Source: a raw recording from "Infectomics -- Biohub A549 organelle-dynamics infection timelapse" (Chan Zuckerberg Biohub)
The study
The archive films live A549 human lung adenocarcinoma cells carrying fluorescent reporters, uninfected or infected with a flavivirus, on a combined label-free and light-sheet microscope. With this marker there are 6 uninfected fields (well C2) and 30 fields labelled dengue virus, MOI 5.

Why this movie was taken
It is one field of the uninfected control, no virus or vehicle added, for comparison with the dengue wells. Nobody chose it for what it shows. The record warns that row C wells look unlike row D whatever their label, so an unrecorded treatment is possible. Left: fluorescence, green = SEC61B (endoplasmic reticulum), magenta = pAL40 (viral infection reporter). From general knowledge, not the record, such sensors sit in the endoplasmic reticulum and move into the nucleus when cut by the viral protease. Right: label-free phase of the same field, one plane. 67 frames, 30 min apart, 3 to 36 h after the other wells were infected (if the archive's time refers to the first frame); 0.227 µm per pixel. The fluorescence projection may not span the cells' whole depth; gamma 0.7, fixed contrast, bright parts may saturate; bleaching, drift and focus are uncorrected. Fields of one well may overlap.

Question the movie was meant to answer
How do the cells, their endoplasmic reticulum and the reporter signal look and behave over this period without added virus?

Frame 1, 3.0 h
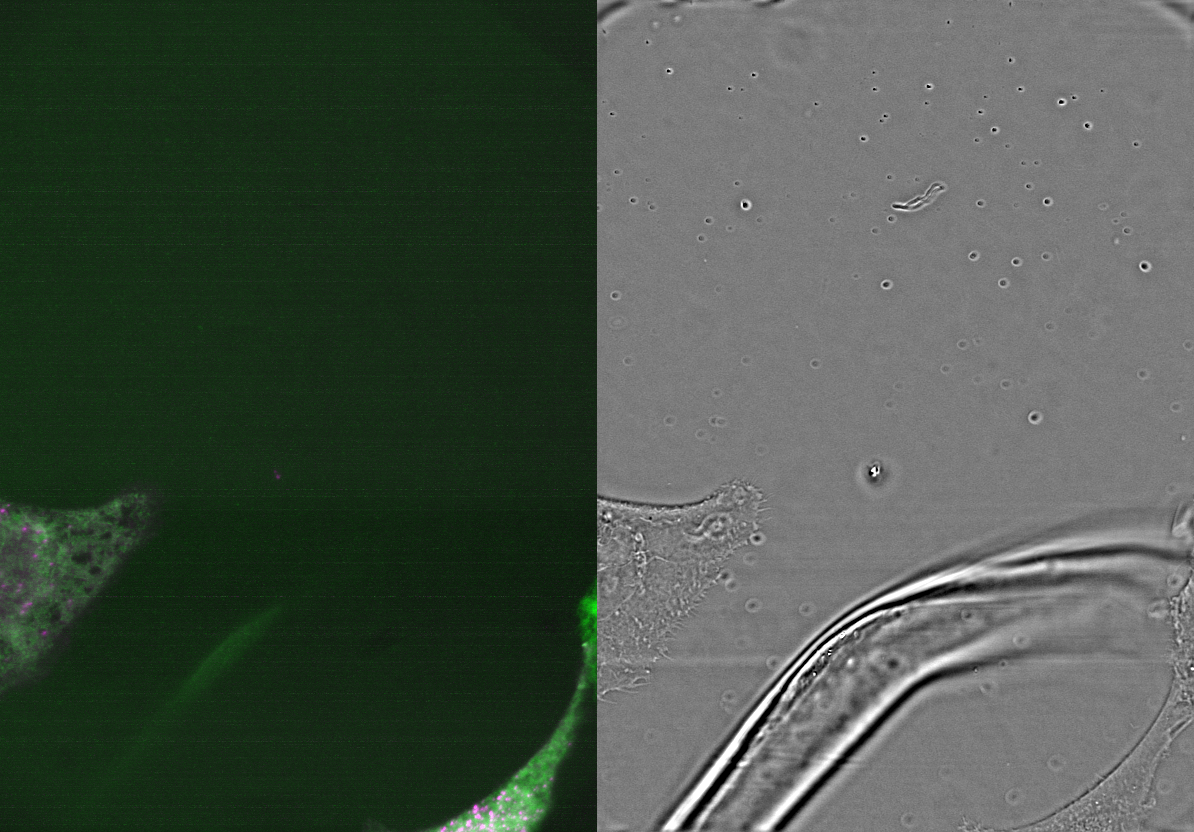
These A549 cells are lung epithelial cells, and here only the edges of a few reach into open substrate they can crawl over. SEC61B, a subunit of the translocon that threads new proteins into the endoplasmic reticulum (ER), marks that membrane network. The pAL40 reporter should stay outside the nucleus unless viral protease cuts it. Dengue replicates on remodelled ER, so this uninfected field tests how the ER and reporter behave without added virus.

The cell at the left is attached and spread, with a blunt protrusion, a smooth concave margin probably held under tension between adhesions, and fine spikes along its other edge. Its ER fills the protrusion as a mesh that thins before the outermost rim; dark gaps are probably vesicles, droplets or other organelles that exclude ER. The lower-right cell is stretched into a narrow arm and has much brighter SEC61B, reflecting higher expression, greater thickness, or both.

pAL40 appears mainly as cytoplasmic puncta over a faint haze. The puncta could be reporter clusters or lysosomes holding reporter or autofluorescent material. At the edge of view, an oval ringed by granules in the left cell is probably part of its nucleus: SEC61B falls to about half its level alongside, while pAL40 haze is only about as strong as in the cytoplasm beside it, so nothing points to nuclear enrichment. The large curved fibre is probably foreign material, and its weak glow should not be read as ER.

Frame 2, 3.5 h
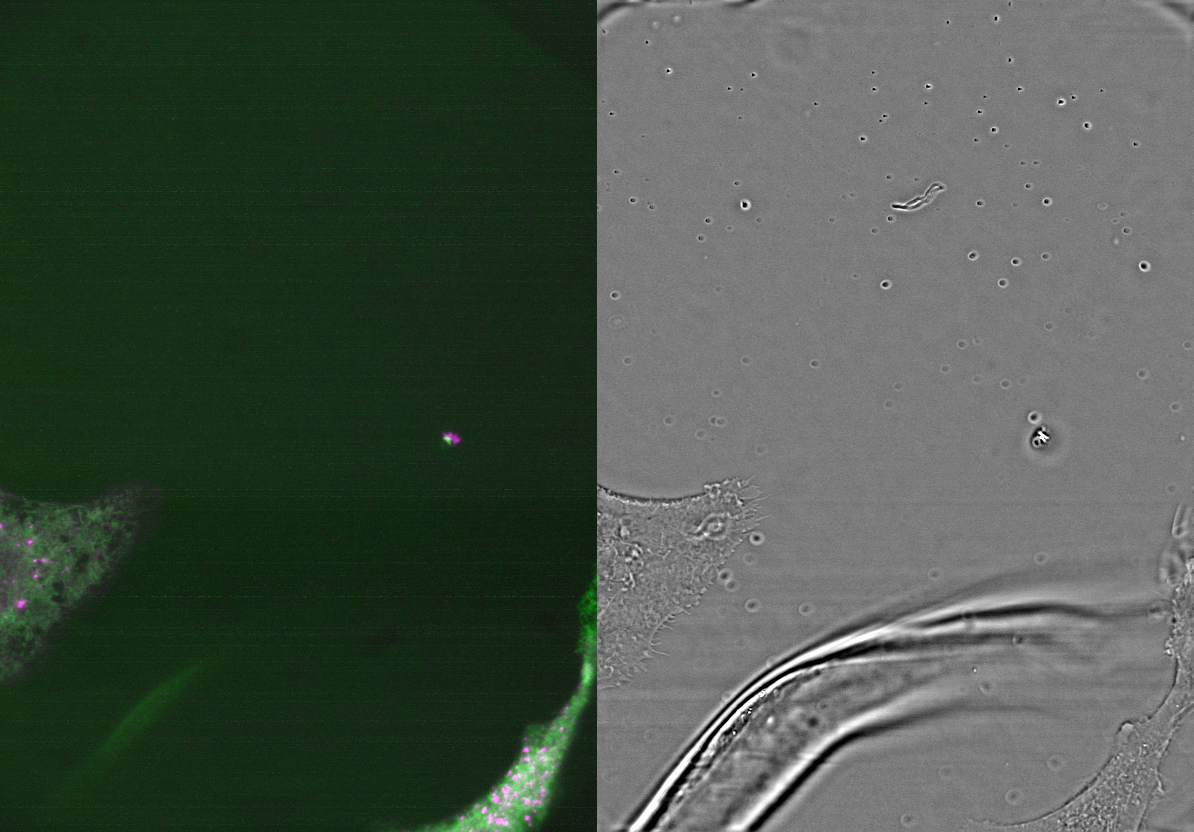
Both cells are remodelling their edges while staying attached. The lower-right cell has widened its arm: a lobe several micrometres across now bulges from the formerly smooth concave side, probably by local actin-driven protrusion or cytoplasm moving in. SEC61B-labelled ER already fills it, so the ER has kept pace with the new shape.

The left cell keeps its reach. Its concave margin has shifted outward slightly while the opposite, spiky edge has drawn back by roughly 2-3 µm. Longer spikes at its tip could be filopodia or fibres left by a retracting rim; half-hour sampling cannot separate these.

pAL40 puncta have rearranged in both cells and now extend further along the arm. Vesicle transport, cell movement or focus could contribute. No clear nuclear accumulation appears, though the nuclei remain poorly seen.

The fibre has shifted and a loose particle has moved about 40 µm, supporting non-cellular material; the particle's signal in both channels shows that such glow does not identify reporter.

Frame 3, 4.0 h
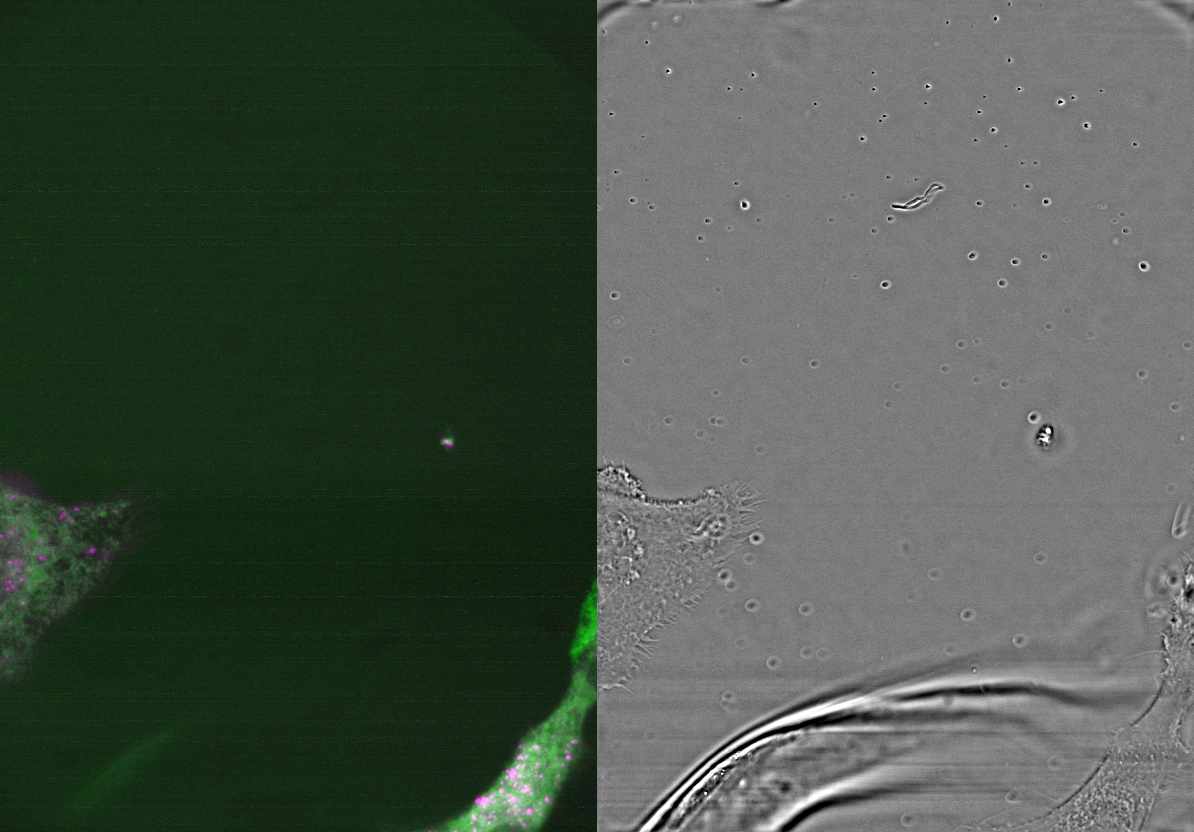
The left cell is pushing out a new protrusion from its formerly smooth concave margin: a lobe about 9 µm wide and 5 µm deep, textured and tipped with short spikes. This looks like an actin-driven ruffle, though an overlapping neighbour could contribute, since the old margin line remains visible beneath it. SEC61B is weak there while a faint pAL40-channel haze is present, so ER may not yet have filled it. Elsewhere the cell holds its spiky tip. Puncta are more clustered at the edge of view, through transport, cell movement or focus.

At lower right, the arm has thickened and the lobe seen at 3.5 h has merged into a smoother flank, consistent with the whole side advancing. The very bright ER above it now ends at a visible boundary and lacks its puncta, so what I called one cell's arm is probably two cells in contact, one expressing more SEC61B.

There is still no clear nuclear reporter, but the nuclei remain poorly seen.

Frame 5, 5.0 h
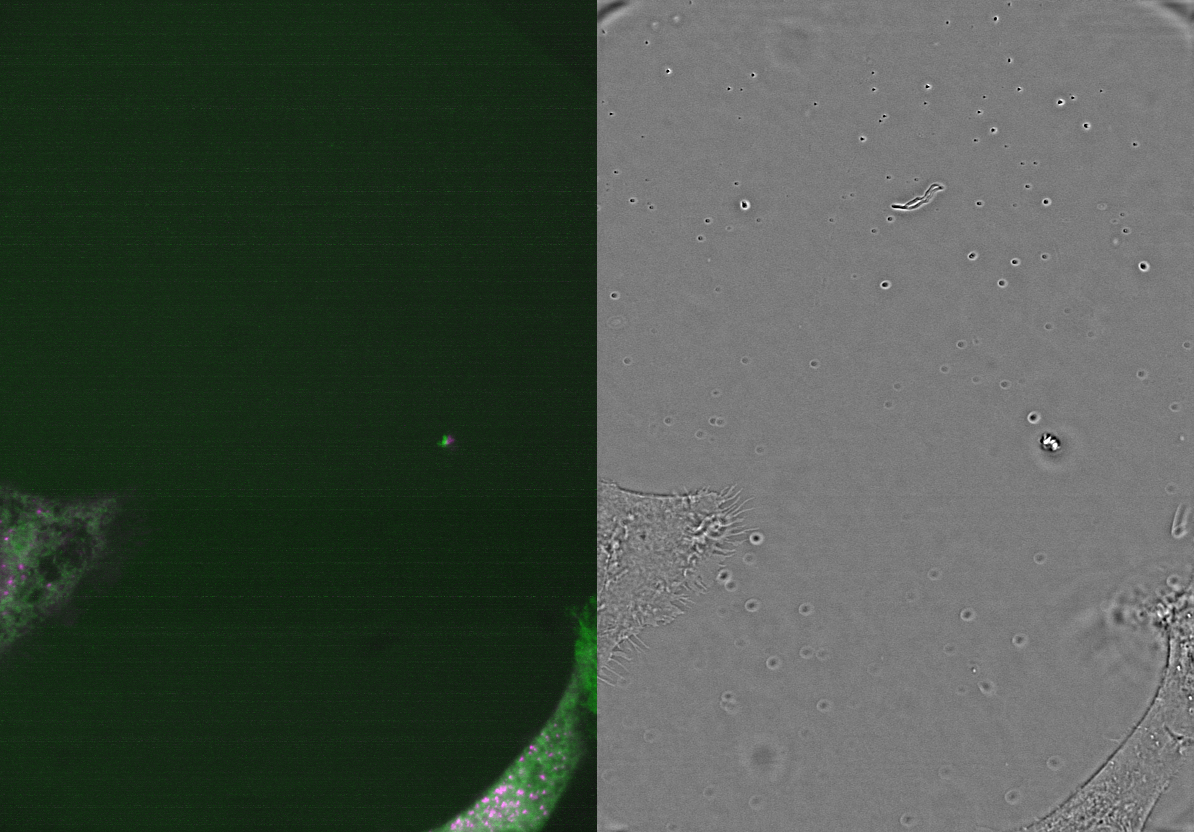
The left cell has withdrawn its new lobe and is now retracting its spiky side. By 4.5 h the lobe and its faint pAL40-channel haze were gone, leaving the smooth concave margin. This fits a ruffle that failed to form lasting adhesions, although a neighbour withdrawing from beneath remains possible. By 5.0 h the lower edge has pulled back several micrometres, leaving long, thin spikes. Many are therefore probably retraction fibres still tethered to the substrate. SEC61B has retreated with the cell body, and ER-free gaps near the tip are more conspicuous, perhaps from organelle crowding or a change in focal depth.

The brightly labelled neighbour at lower right pushed a broad front into view by 4.5 h, then narrowed to a ragged, spiky edge, while the notch between the cells straightened into one concave contour. That suggests shared tension across their contact; a visible boundary supports two cells.

pAL40 stays punctate, with no recognisable nuclear signal. The fibre has drifted away, confirming that it was not cellular.

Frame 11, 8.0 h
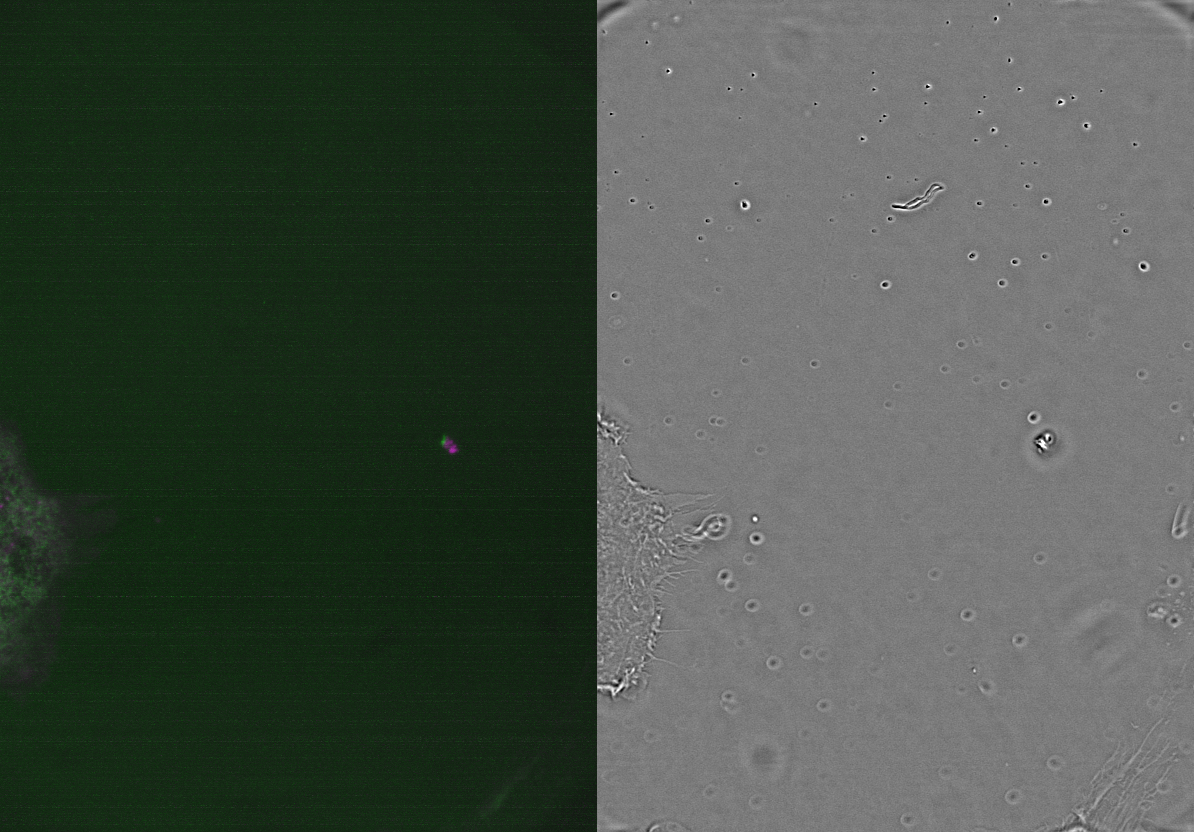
The lower-right cell has pulled its whole arm out of the field, either by releasing it as a tail or by rounding up, as cells do on entering mitosis. Its bright neighbour's ER left first, between 5.5 and 6.0 h, though a ruffled edge lingered to about 6.5 h. The arm then tapered to a point and lost most pAL40 puncta by about 7.0 h, while SEC61B-labelled ER still filled it. Between 7.5 and 8.0 h everything visible of it withdrew, leaving long, nearly parallel retraction fibres with only a faint SEC61B-channel trace. The fibres lead down to a high-contrast arc at the border, as the edge of a thick, rounded body would give. In another uninfected field of this well a spread cell was already in anaphase, ringed by such fibres, one frame later, so mitotic rounding is probable, although the body is out of view.

The left cell ruffled along its upper side around 7.0 h, then by 8.0 h had pulled its pointed tip back roughly 10 µm into a broader, spike-fringed front. Its ER withdrew too, leaving faint pAL40-channel haze over the thin margin. Similar haze accompanied the ruffle and the neighbour's edge at 6.0 h, so it is not confined to SEC61B-rich regions; cytosolic reporter or autofluorescence is possible. Weaker SEC61B may reflect thinning, focus or bleaching; comparable early dimming in other wells favours bleaching or illumination as a contributor. Nuclear reporter is not assessable here.

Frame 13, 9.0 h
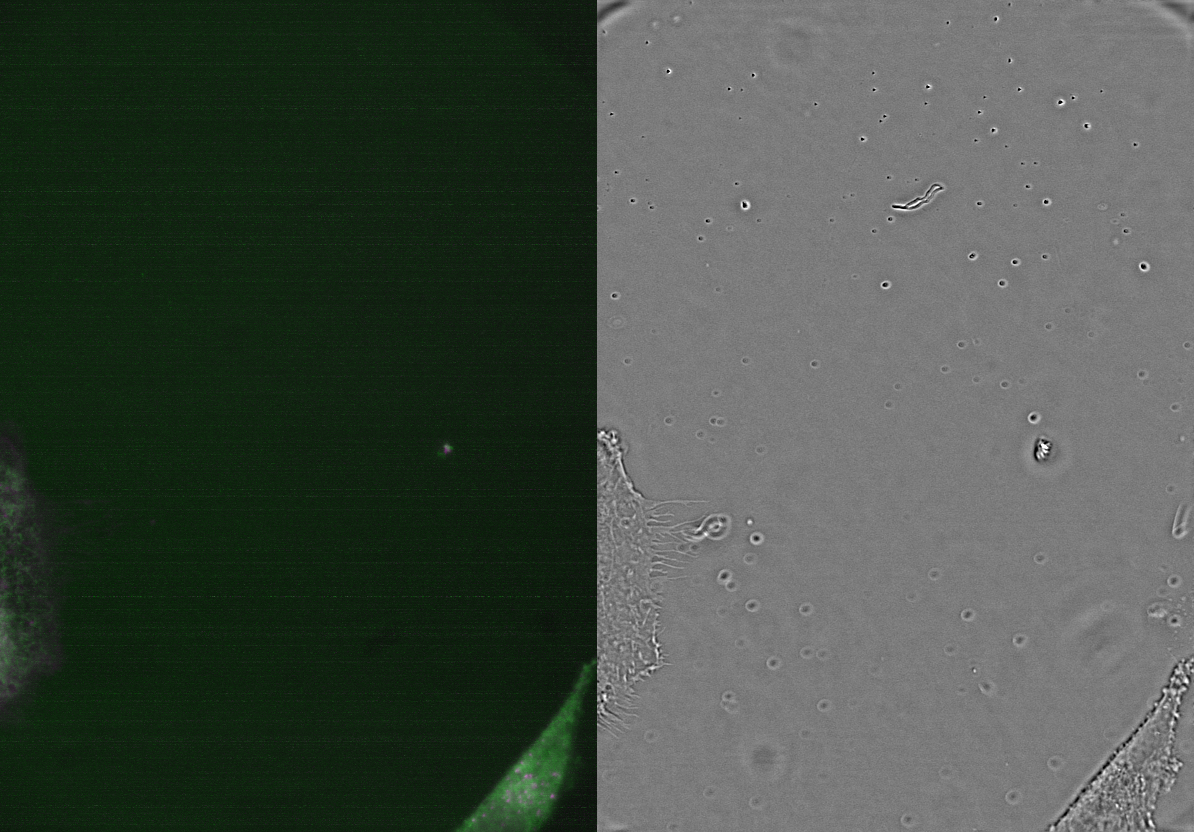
The cell that had withdrawn at lower right respreads along its own retraction fibres, probably as a daughter leaving mitosis. At 8.0 h only fibres remained; by 8.5 h a tapered arm more than 40 µm long lay over them, and it holds its position at 9.0 h. Small round beads, mostly 1-2 µm and probably blebs of the cortex, line both flanks, and the cytoplasm is suddenly much more granular than at 7.5 h. In another uninfected field of this well, a cell seen in anaphase gave daughters that had respread half an hour later, one of them granular and bleb-fringed, the same sequence in the same time. Daughters are known to respread along retraction fibres into the mother's footprint [PMC7614879]. The division itself lies outside the view, so brief contraction without division remains possible. SEC61B-labelled ER fills the arm almost to its tip, with pAL40 puncta in its broader base; no nuclear outline is clear enough to judge reporter.

The left cell narrows its side facing open substrate, leaving comb-like spikes, probably retraction fibres, while its lower margin, after pulling back at 8.5 h, spreads about 12 µm by 9.0 h. ER follows it, consistent with a shift in protrusive activity. Its fainter look at 9.0 h partly reflects a drop in background across the whole image.

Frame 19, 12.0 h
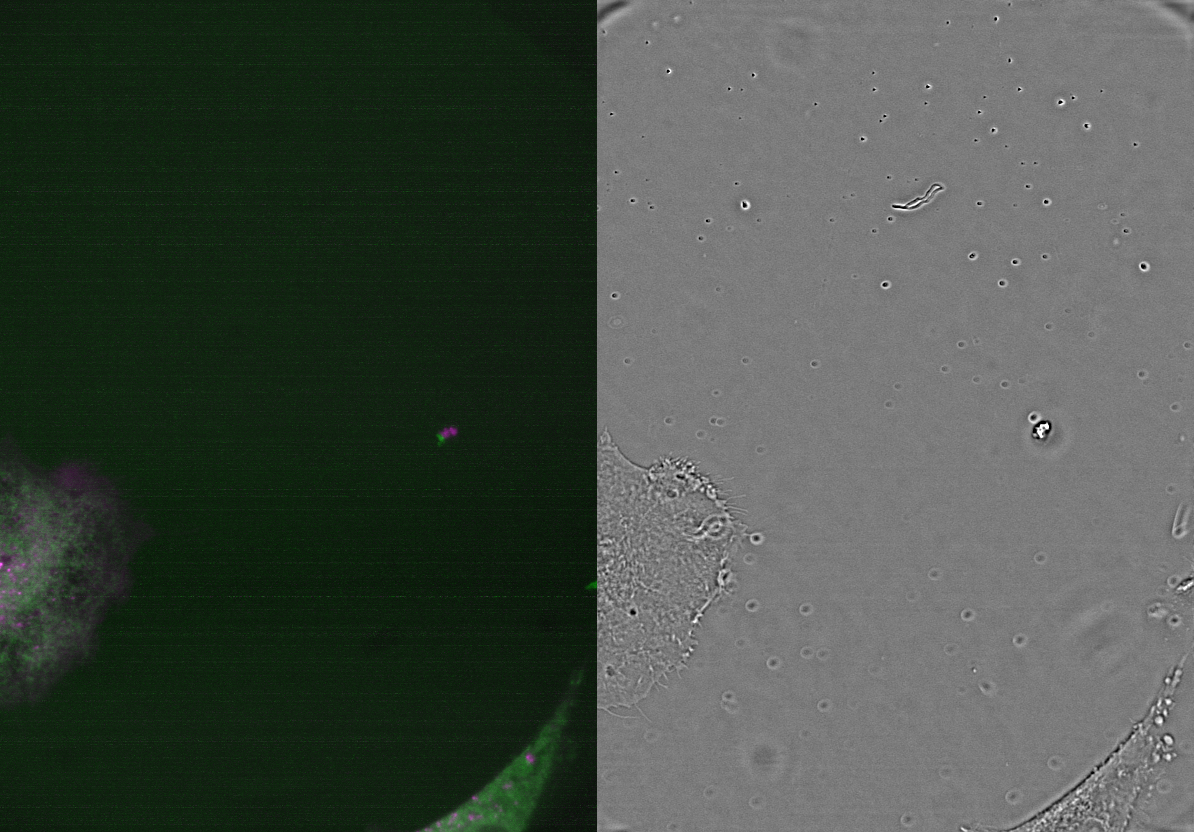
The left cell has turned a contracted margin into a broad leading front, advancing about 15-20 µm onto open substrate, mostly between 10.0 and 11.5 h. Ruffles appear first along its lower edge (9.5-10.5 h), then toward the upper side by 11.5 h. This fits shifting sites of actin-driven protrusion, with the spike-fringed margin filled in as lamella.

SEC61B-labelled ER follows as a mesh that stops short of the rim. The pAL40-channel haze tracks the ruffles and is weak in SEC61B, which strengthens the idea of a cytosolic signal in thick, ER-poor folds, though autofluorescence remains possible. Puncta gather deeper in the body, consistent with clustered lysosomes or reporter aggregates. In the lower-right cell a SEC61B-poor oval, probably its nucleus, shows briefly at the base at 9.5 h and again at 12.0 h, with less pAL40 than the cytoplasm around it at 9.5 h.

The lower-right arm keeps its bleb-like beads while it thins to a strand, its ER withdrawing from the tip as its base broadens by several micrometres, suggesting reorientation. A SEC61B-positive structure enters above it by 11.5-12.0 h, ruffled in phase, probably another cell's process.

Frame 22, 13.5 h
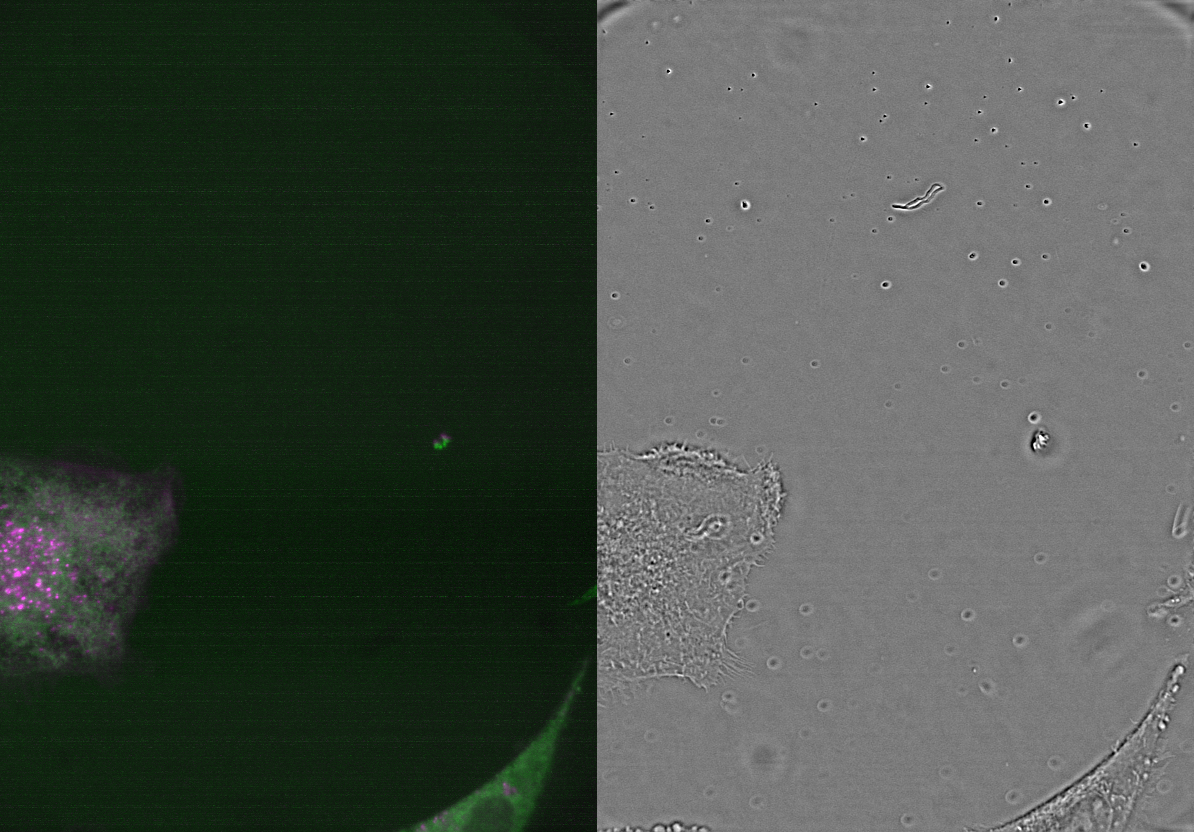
The left cell is turning its front toward its upper side and drawing more of its body into view. A thick ruffle at the lower corner at 12.5 h has gone by 13.0 h, when another rises at the upper corner. By 13.5 h ruffling spans the upper edge and adjoining front, which has advanced roughly 8-10 µm, while the lower margin pulls in and leaves spikes. Protrusion and contraction are probably dividing between opposite flanks, which would steer the cell. pAL40-channel haze again follows each ruffle.

Many more puncta enter with the cell, in a dense cluster behind the ER mesh. This fits perinuclear lysosomes or reporter clusters carried forward, rather than new reporter production.

The lower-right cell brings its nucleus into view from 12.5 h: an oval at the base with a sharp SEC61B rim, as expected of ER continuous with the nuclear envelope, and compact bodies inside in phase, probably nucleoli. SEC61B inside is about half that of the cytoplasm, and pAL40 haze is equal to or slightly below the cytoplasm's, with puncta lying outside. This is good evidence against nuclear reporter in this cell. Its ER again reaches the arm's tip. The neighbour's process above swells with ruffles at 12.5 h, then thins.

